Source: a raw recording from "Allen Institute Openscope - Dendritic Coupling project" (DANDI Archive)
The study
Awake head-fixed mice, free to run on a wheel, watch Gabor-patch sequences and natural movies to which they were habituated; in later sessions the patterns are violated. Two depths of a visual area are imaged at once to ask whether coupling between apical dendrites and somata depends on how well input matches prediction.

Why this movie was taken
It is one excerpt of many recordings, not chosen for its content, with movies in their habitual forward direction. Female mouse 655042 (Cux2-CreERT2;Camk2a-tTA;Ai93, 100 days old), anteromedial visual area; GCaMP6f in layer 2/3 pyramidal neurons brightens as calcium rises. Left: nominal 50 µm, aimed at apical dendrites (may include upper somata). Right: nominal 150 µm, aimed at cell bodies. Crosstalk can ghost bright cells between panels. Forward movies: 'worms' 0.7-9.7 s, 'flower' 10.7-19.7 and 20.7-29.7 s, 'worms' 30.7-39.7 s, 'flower' 40.7-49.7 s, with 1 s blanks between. Recorded running speed is 0 throughout. Clip 0-50.27 s, 160 frames, each averaging 3 raw frames (9.5 Hz), about 0.31 s apart. Motion-corrected and denoised by the authors; fixed contrast set separately per panel, gamma 0.7. Scale not recorded; orientation may be rotated or mirrored.

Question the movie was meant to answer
Does calcium activity change in either plane during familiar movies and blanks, where and when, and do the planes change together?

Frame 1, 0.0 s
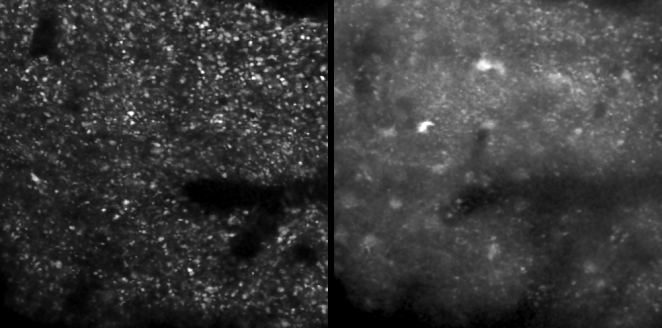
The tissue is the superficial cortex of an awake, stationary mouse, in the anteromedial visual area, where layer 2/3 pyramidal neurons send apical dendrites toward the pia. In general, these tufts receive much long-range and feedback input, while basal and perisomatic synapses carry more feedforward and local drive. Calcium enters through voltage-gated channels during somatic spikes, and through NMDA receptors and calcium channels during dendritic events. GCaMP6f reports both, with a decay of several hundred milliseconds, so closely spaced spikes merge. The experiment asks whether familiar movies engage the two compartments together.

In the shallow plane, labelled processes pack the neuropil as small puncta, probably dendrites cut in cross-section as they rise or branch. Unlabelled blood vessels leave dark gaps, and a large one also shadows the deeper plane. There, diffuse neuropil signal dominates, with a few soma-sized profiles. Two stand out, one a crescent as expected where GCaMP fills cytoplasm but not the nucleus. Many of the fine deep puncta lie where shallow puncta lie, as crosstalk would produce, so they cannot be counted as independent deep neurites.

The first movie begins at 0.7 s, so this is a pre-stimulus reference. The bright cells may be spiking spontaneously or simply hold more indicator or resting calcium; one frame cannot separate these. Panel contrasts differ, so brightness cannot be compared between depths.

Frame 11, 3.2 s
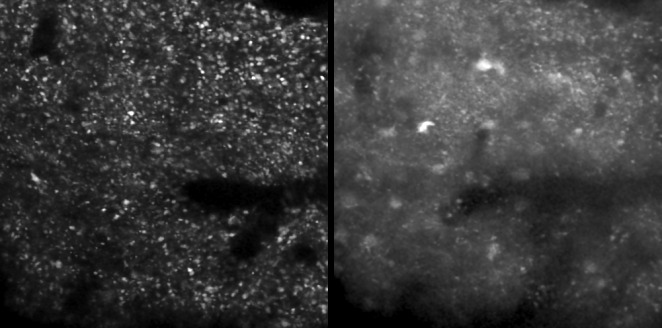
Neither compartment answers the onset of the familiar "worms" movie with a visible calcium rise. From just before the movie starts at 0.7 s to about 2.5 s into it, the shallow dendritic puncta keep their pattern, and the deeper somata and neuropil stay at about their starting level, with only small variation. This does not mean the cells are silent. Layer 2/3 pyramidal neurons generally fire sparsely, and single spikes or small dendritic inputs could be lost in the averaging, denoising and fixed contrast. Habituation or the animal's stillness might also keep responses low, but this interval cannot test either.

The two brightest deep cells, including the crescent, show no visible change for longer than an isolated GCaMP6f transient should last. That favours high indicator content or raised resting calcium over a brief spontaneous burst, although sustained firing remains possible. The brightest part of the crescent is at the top of the display range, so only its dimmer rim could show a further rise. With no event in either plane, coupling between them cannot yet be judged.

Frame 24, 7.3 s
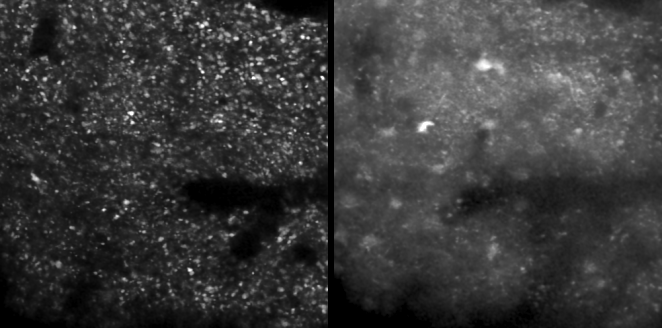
The imaged population still shows no visible calcium response as the familiar "worms" movie runs from about 2.5 to 6.6 s after onset. The shallow dendritic puncta keep their pattern, and the deeper neuropil and somata stay near their earlier level. So there is no sign of a delayed population response that the previous interval would have missed, although sparse spiking could still go undetected.

A thin, oblique process lies in the deeper plane between the two brightest cells. It is already traceable at 3.2 s, and by 7.3 s its lower part stands out marginally better while its upper part is slightly weaker. A calcium rise should brighten the stretch as a whole, so this slow redistribution fits a standing dendrite or axon passing slightly through focus better than an event. Nothing in the shallow plane or in a nearby soma changes with it, and it says nothing about coupling.

The two brightest cells show no visible change, further favouring high indicator content or resting calcium over a brief burst.

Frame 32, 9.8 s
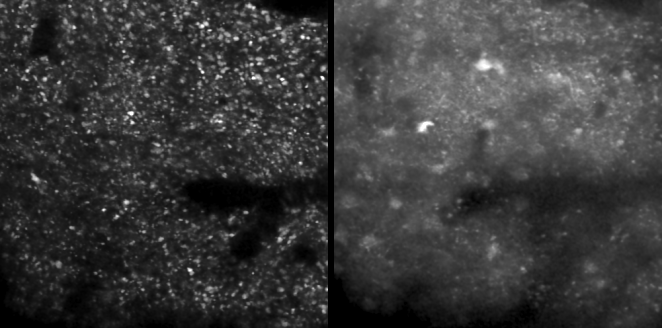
The last seconds of "worms" bring no visible population response in either compartment. The shallow dendritic puncta keep their arrangement and approximate brightness, and most deeper somata and neuropil fluctuate only slightly. The movie ended at 9.7 s, so the current frame falls too close to the blank to test for an offset response, given GCaMP6f's kinetics and the frame averaging.

The thin, oblique deep process noted at 7.3 s is slightly weaker but still traceable against the surrounding neuropil, mainly because its upper part has lost contrast. The loss has been gradual, over several seconds, and had begun well before 7.3 s, which is slower than GCaMP6f should fall after a brief event and follows no visible rise. A slight change of focus on a fine standing process is the likelier cause, although a slow drop in its resting calcium is not excluded. One faint process of unknown parent cell says nothing about coupling.

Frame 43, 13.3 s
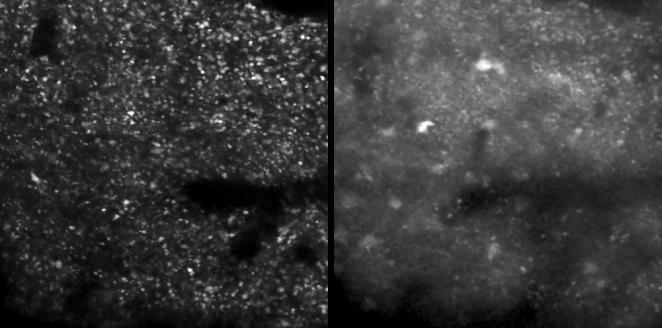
Neither compartment visibly responds to the end of "worms", the 1 s blank, or the first 2.6 s of "flower". The shallow dendritic puncta keep their arrangement and brightness, and the deep somata and neuropil change only by a few percent. GCaMP6f rises within a few hundred milliseconds of a burst, so a strong, widely shared offset or onset response should have shown by now. Its absence fills the gap left at 9.8 s and extends the null result to a second familiar movie.

The cells may be firing too sparsely to see, or these movies may drive the imaged neurons weakly. Habituation is another possibility, but without an unfamiliar comparison it remains a guess. The thin deep process reaches its weakest contrast so far across the blank and the new movie but can still be traced, so it is a standing neurite that has not switched off with the stimulus. The two brightest cells stay steady across the change of stimulus, so their brightness does not appear to depend on which movie is showing. Shared stillness in the two planes is not evidence of coupling.

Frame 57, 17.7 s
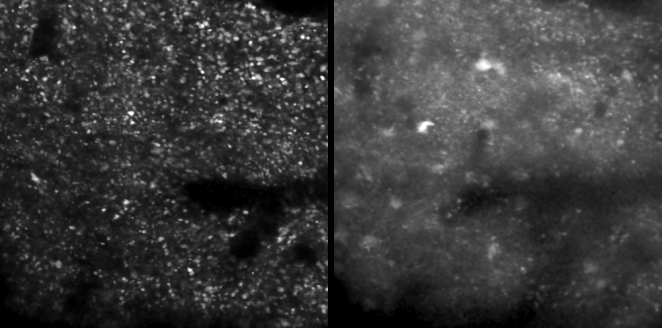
Both compartments stay at baseline through the middle of "flower", from about 2.6 to 7.0 s after its onset. The shallow dendritic puncta keep their pattern, and the deep somata and neuropil show only slow changes of a few percent. The first "flower" showing therefore resembles "worms" so far, with neither an early nor a delayed shared response. The changing content of the movie does not visibly recruit a group of these neurons, though sparse spikes or small inputs to single branches could still go undetected.

The oblique deep process between the two brightest cells slowly regains some contrast. It does so over seconds, without the fast onset of a calcium transient, as a fine neurite would if it drifted back toward focus. The two brightest cells hold steady, again favouring high indicator content or resting calcium. Without a transient in either plane, coupling remains untested.

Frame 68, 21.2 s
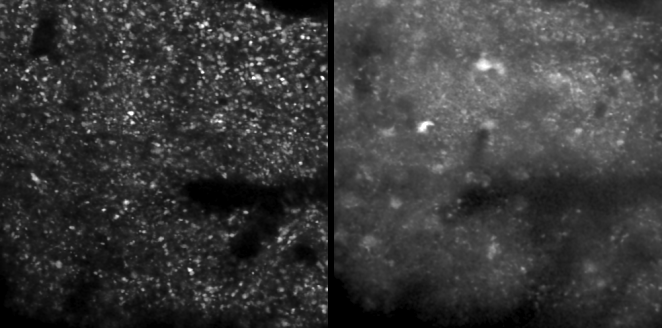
Neither compartment visibly responds to the last 2 s of the first "flower", its end at 19.7 s, or the blank that follows. The shallow dendritic puncta keep their pattern, and the deep somata and neuropil change by no more than a few percent. The first "flower" showing therefore ends without a visible shared response, as "worms" did. About 1.5 s has passed since it ended, long enough for GCaMP6f to report a strong offset burst. The repeat began only 0.5 s ago, so a slower onset response could still be developing.

Removing the image also brings no visible fall in neuropil signal, so there is no sign that the movie had been holding shared activity above baseline, although a small drop could be missed. The oblique deep process between the two brightest cells stays traceable as the movie ends and the blank passes, with no rise and decay. Coupling remains untested.

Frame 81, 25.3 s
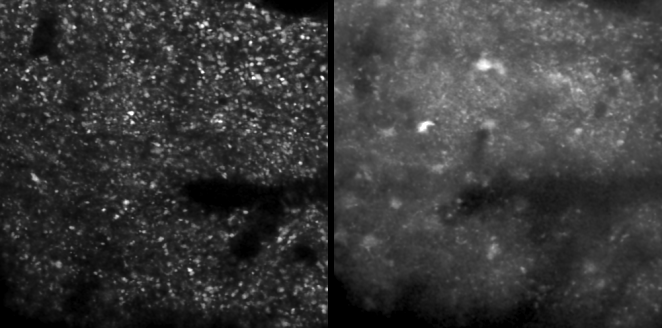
Neither compartment visibly responds to the repeat of "flower", from about 0.5 to 4.6 s after its onset. The shallow dendritic puncta keep their pattern and brightness, and the deep somata and neuropil stay within frame-to-frame flicker. This answers the question left open at 21.2 s: no slower shared onset response developed, although GCaMP6f has had ample time to report one.

The first showing was also quiet over the same part of the movie, so the repeat brings neither visible facilitation nor a response to the recurrence itself. It cannot show adaptation either, because there was no visible first response to shrink. Sparse spikes or inputs confined to single branches could still be hidden by the averaging and denoising.

The crescent cell and its bright neighbour remain bright, with only slight changes in outline that small residual movement could explain. Without a transient in either plane, coupling remains untested.

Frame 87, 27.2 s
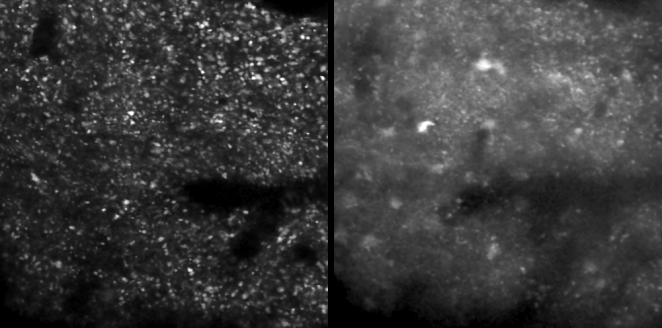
Neither compartment visibly responds from about 4.6 to 6.5 s into the repeated "flower". The shallow dendritic puncta keep their pattern, and the deep somata and neuropil vary only within frame-to-frame flicker. The same stretch of the first showing was also quiet, so neither pass shows this part of the movie recruiting a visible group of neurons. That agreement cannot separate weak drive from habituation or from firing too sparse to detect.

The faint oblique process between the two brightest deep cells can be made out through this interval at nearly constant contrast, without a rise and decay. It is probably a standing neurite near the detection limit. The crescent cell and its bright neighbour remain steady, and coupling remains untested.

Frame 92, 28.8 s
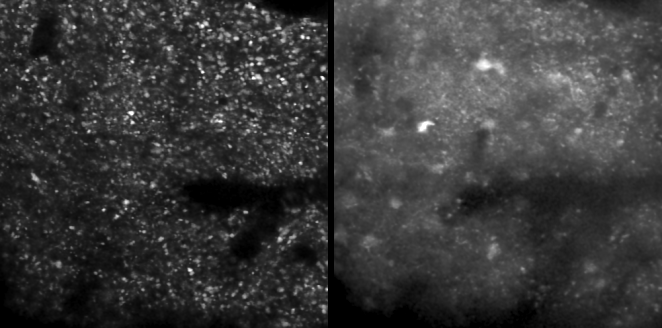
Neither compartment visibly responds from about 6.5 to 8.1 s into the repeated "flower". The shallow dendritic puncta keep their pattern, and the deep somata and neuropil vary only within frame-to-frame flicker. The matching stretch of the first showing was also quiet, so nearly the whole repeat has now passed without visibly recruiting a shared group of neurons on either pass.

A fine, curved, probably neuritic process to one side of the larger, non-crescent bright cell in the deep plane stays traceable throughout. It has no counterpart in the shallow view, so it is probably a real deep process, whereas many small bright profiles around it coincide with shallow puncta and are probably crosstalk. The curved process shows no strong local calcium transient during these 1.6 s and no sign of a large focal shift in the deep plane. Weak inputs or single spikes could still be lost in the averaging and denoising. The two brightest cells remain steady, and coupling remains untested.

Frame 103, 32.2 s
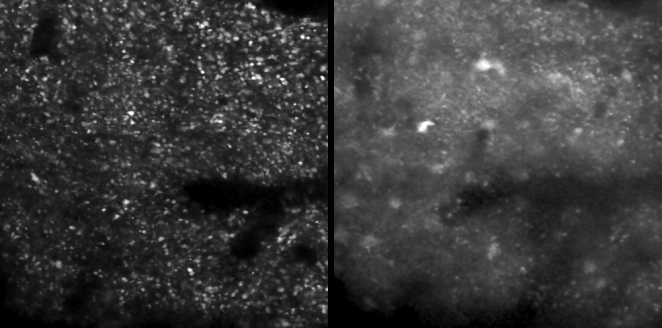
Neither compartment visibly responds to the end of the repeated "flower" at 29.7 s, the 1 s blank, or the first 1.5 s of the returning "worms". The shallow dendritic puncta keep their pattern, and the deep somata and neuropil vary only within frame-to-frame flicker. GCaMP6f has had time to report a strong shared burst at either transition, although a slow response to "worms" could still develop.

The first onset of "worms" was also quiet. Its return after two showings of "flower" therefore adds no visible response to the change of movie. That could mean the switch is well predicted, weakly driving, or answered by spikes too sparse to see; the null result cannot separate these.

The curved process beside the larger, non-crescent bright cell stays traceable through movie, blank and movie, which fits a standing neurite with steady indicator rather than stimulus-driven calcium. The two brightest cells remain steady, and coupling remains untested.

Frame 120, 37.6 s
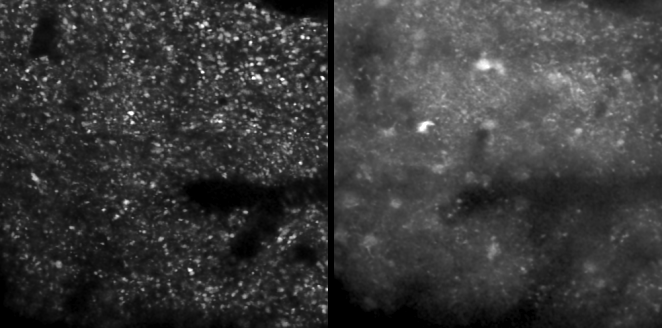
Neither compartment shows a calcium transient from about 1.5 to 6.9 s into the returning "worms", so the slow response left open at 32.2 s did not appear. Most shallow dendritic puncta keep their pattern, and the deep somata and neuropil vary by only a few percent. The same stretch of the first showing was also quiet, so repeating this movie after two showings of "flower" neither recruits nor suppresses a visible group of neurons.

A small group of shallow processes beside a branch of the main vessel is changing slowly. A band that was bright at the start has faded over tens of seconds, while a spot a few puncta-widths away brightens by about 10% in this interval. Opposite, gradual changes side by side suggest that labelled processes are drifting through the focal plane next to the vessel; calcium transients would rise in a fraction of a second. The deep view repeats the change faintly at the same place, as crosstalk would, so it is not joint activity of dendrite and soma.

The oblique process between the two brightest deep cells passes through a slow, shallow maximum of contrast around 33 to 36 s that began building before this movie. It is not a response locked to the movie and fits a standing neurite. The crescent cell and its bright neighbour change only slightly. Coupling remains untested.

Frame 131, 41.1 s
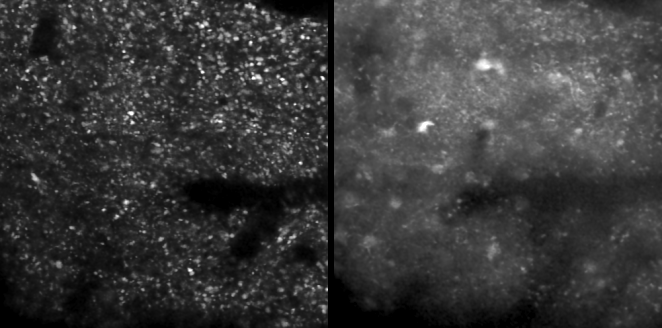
Neither compartment visibly responds to the last 2 s of the returning "worms", its end at 39.7 s, or the following blank. Most shallow dendritic puncta keep their pattern, and the deep somata and neuropil vary by only a few percent. About 1.4 s has passed since the movie ended, time enough for GCaMP6f to report a strong shared offset burst. "Flower" restarted only 0.4 s ago, so its onset response cannot yet be judged.

Both showings of "worms" have now passed without visibly recruiting a shared group of neurons. The deep neuropil does not dim in the blank either, so again there is no sign of shared activity held up by the movie, though a small drop could be missed.

The clearest change is in one shallow punctum beside the branch of the main vessel, which dims by about 13%. A compact spot at the same place in the deep view dims by about 4%, which marks it as a ghost of the shallow punctum and not a deep cell. The dimming starts before the movie ends and lasts several seconds, and the spot shifts slightly as it fades, so the process is probably sliding out of focus; GCaMP6f should decay faster. Such paired change must not be read as coupling.

The two brightest cells stay steady, and coupling remains untested.

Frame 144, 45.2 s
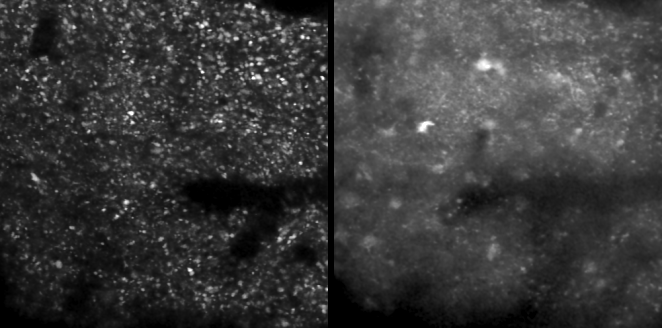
Neither compartment visibly responds from about 0.4 to 4.5 s into the third "flower", which settles the onset question left open at 41.1 s. Most shallow dendritic puncta keep their pattern, and the deep somata and neuropil vary by only a few percent, although GCaMP6f has had ample time to report a strong shared burst. The few shallow puncta that do change, by 6 to 8%, do so gradually and in both directions, one brightening as its immediate neighbour dims. That is what slow displacement of fine processes produces, and not what a shared input would do.

The opening of "flower" has now been quiet three times, twice after "worms" and once after itself. The preceding movie therefore makes no visible difference to these neurons, as might be expected if the sequence is well predicted, but equally if these movies drive them weakly or their spikes are too sparse to see.

The faint oblique neurite between the two brightest deep cells stays traceable and, if anything, loses a little contrast through the interval, with no calcium rise. The two brightest cells remain steady, and coupling remains untested.

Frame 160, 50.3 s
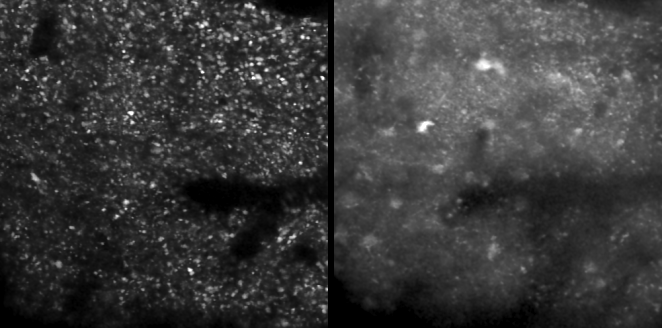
Neither compartment shows a calcium transient from about 4.5 s into the third "flower" to its end at 49.7 s. The deep somata and neuropil vary by only a few percent. The recording stops about 0.6 s into the blank, so a strong, fast offset burst is unlikely, but a slower one would be cut off.

The shallow puncta keep their overall pattern, but not all are unchanged: compared with the first seconds, roughly a tenth are more than 5% brighter and about as many more than 5% dimmer, a few by over 10%. These shifts build over tens of seconds in both directions, with no link to movie boundaries, so slow movement of the tissue through focus explains them better than spiking. Slow change in resting calcium is not excluded.

The oblique neurite between the two brightest deep cells stays traceable into the blank, which supports a standing process. The two brightest cells have held nearly steady for 50 s, apart from a rise of about 5% between the larger cell and its side arm over the last few seconds, too small to separate from a slight shift in outline. Their constancy fits high indicator content or resting calcium better than bursts, though sustained firing is not excluded and the crescent's core is too bright on the display to show a rise.

All five showings have thus passed without visibly recruiting a shared group of neurons in either plane. Sparse coding, weak drive and habituation remain possible explanations. Without transients, coupling is untested rather than absent.

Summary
In the anteromedial visual area, layer 2/3 pyramidal neurons send apical dendrites toward the pia, where tufts generally receive much feedback and long-range input, while basal and perisomatic synapses carry more feedforward and local drive. Spikes and dendritic events admit calcium, which GCaMP6f reports with a decay of several hundred milliseconds.

In this awake, stationary mouse, neither compartment showed a calcium transient in 50 s, through "worms" (0.7-9.7 s and 30.7-39.7 s), "flower" (10.7-19.7, 20.7-29.7 and 40.7-49.7 s) and the blanks between them. Mean brightness of each plane stayed within about 1%. What did change was slow: about a tenth of shallow puncta brightened by more than 5% from start to end and about as many dimmed, most clearly beside a branch of the main vessel, probably as fine processes drifted through focus. Two deep cells, one a crescent, remained bright throughout. A faint oblique neurite between them was traceable all along, weakest around 10-15 s and clearest in the early seconds and around 33-36 s, without a fast rise and decay. Sparse firing, weak drive and habituation could each explain the quiet, and the movie cannot separate them.

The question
The movie answers this partly. It shows no strong response in either plane at any movie onset, offset, repeat or switch: no spot rose by as much as 7% within a second. A brief brightening of about 20% in a shallow punctum, or 10% in a soma-sized profile, would have stood out if denoising preserved it. In the same mouse two days earlier, running and watching Gabor sequences, transients of 40-60% appeared in both planes, so the indicator could report activity. Single spikes and small inputs to individual branches remain undecided. Whether the planes change together is not answered. The only paired changes are faint deep copies of shallow puncta at the same place, which are probably crosstalk and not coupling. The last blank is cut off after about 0.6 s, and no unfamiliar stimulus was shown, so habituation cannot be tested.

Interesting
1. The quiet extends beyond this area. The primary visual cortex of the same mouse, in a partly overlapping stretch of the session, also shows no transient, which points to the animal's state, the familiar stimuli or the day's recording more than to this area. Stillness alone is not enough: two other mice had clear transients while stationary. My confidence in the shared quiet is good, in its cause low. Pupil size and running bouts from the same session would help.

2. Two deep cells stay bright for 50 s while most neighbours are dim. High indicator content or raised resting calcium is likely, sustained firing less so. The crescent shape suggests that the nucleus of that cell still excludes GCaMP, but its core is at the display limit, so only its rim shows that it is steady. Calcium-insensitive excitation, or a red reference protein, would separate indicator amount from calcium.

3. Beside the vessel branch, a bright shallow band fades over tens of seconds as spots next to it brighten. Processes sliding through focus, perhaps with movement near the vessel, would do this; slow change in resting calcium is less likely. A reference fluorophore or repeated z-stacks would decide.

4. Shallow puncta are larger, brighter and denser on one side of the field, away from the main vessel, in every frame. This could reflect clustered dendrites or patchy expression, but a plane tilted relative to the pia, or vessel shading, is equally plausible. A z-stack with traced dendrites would test it.

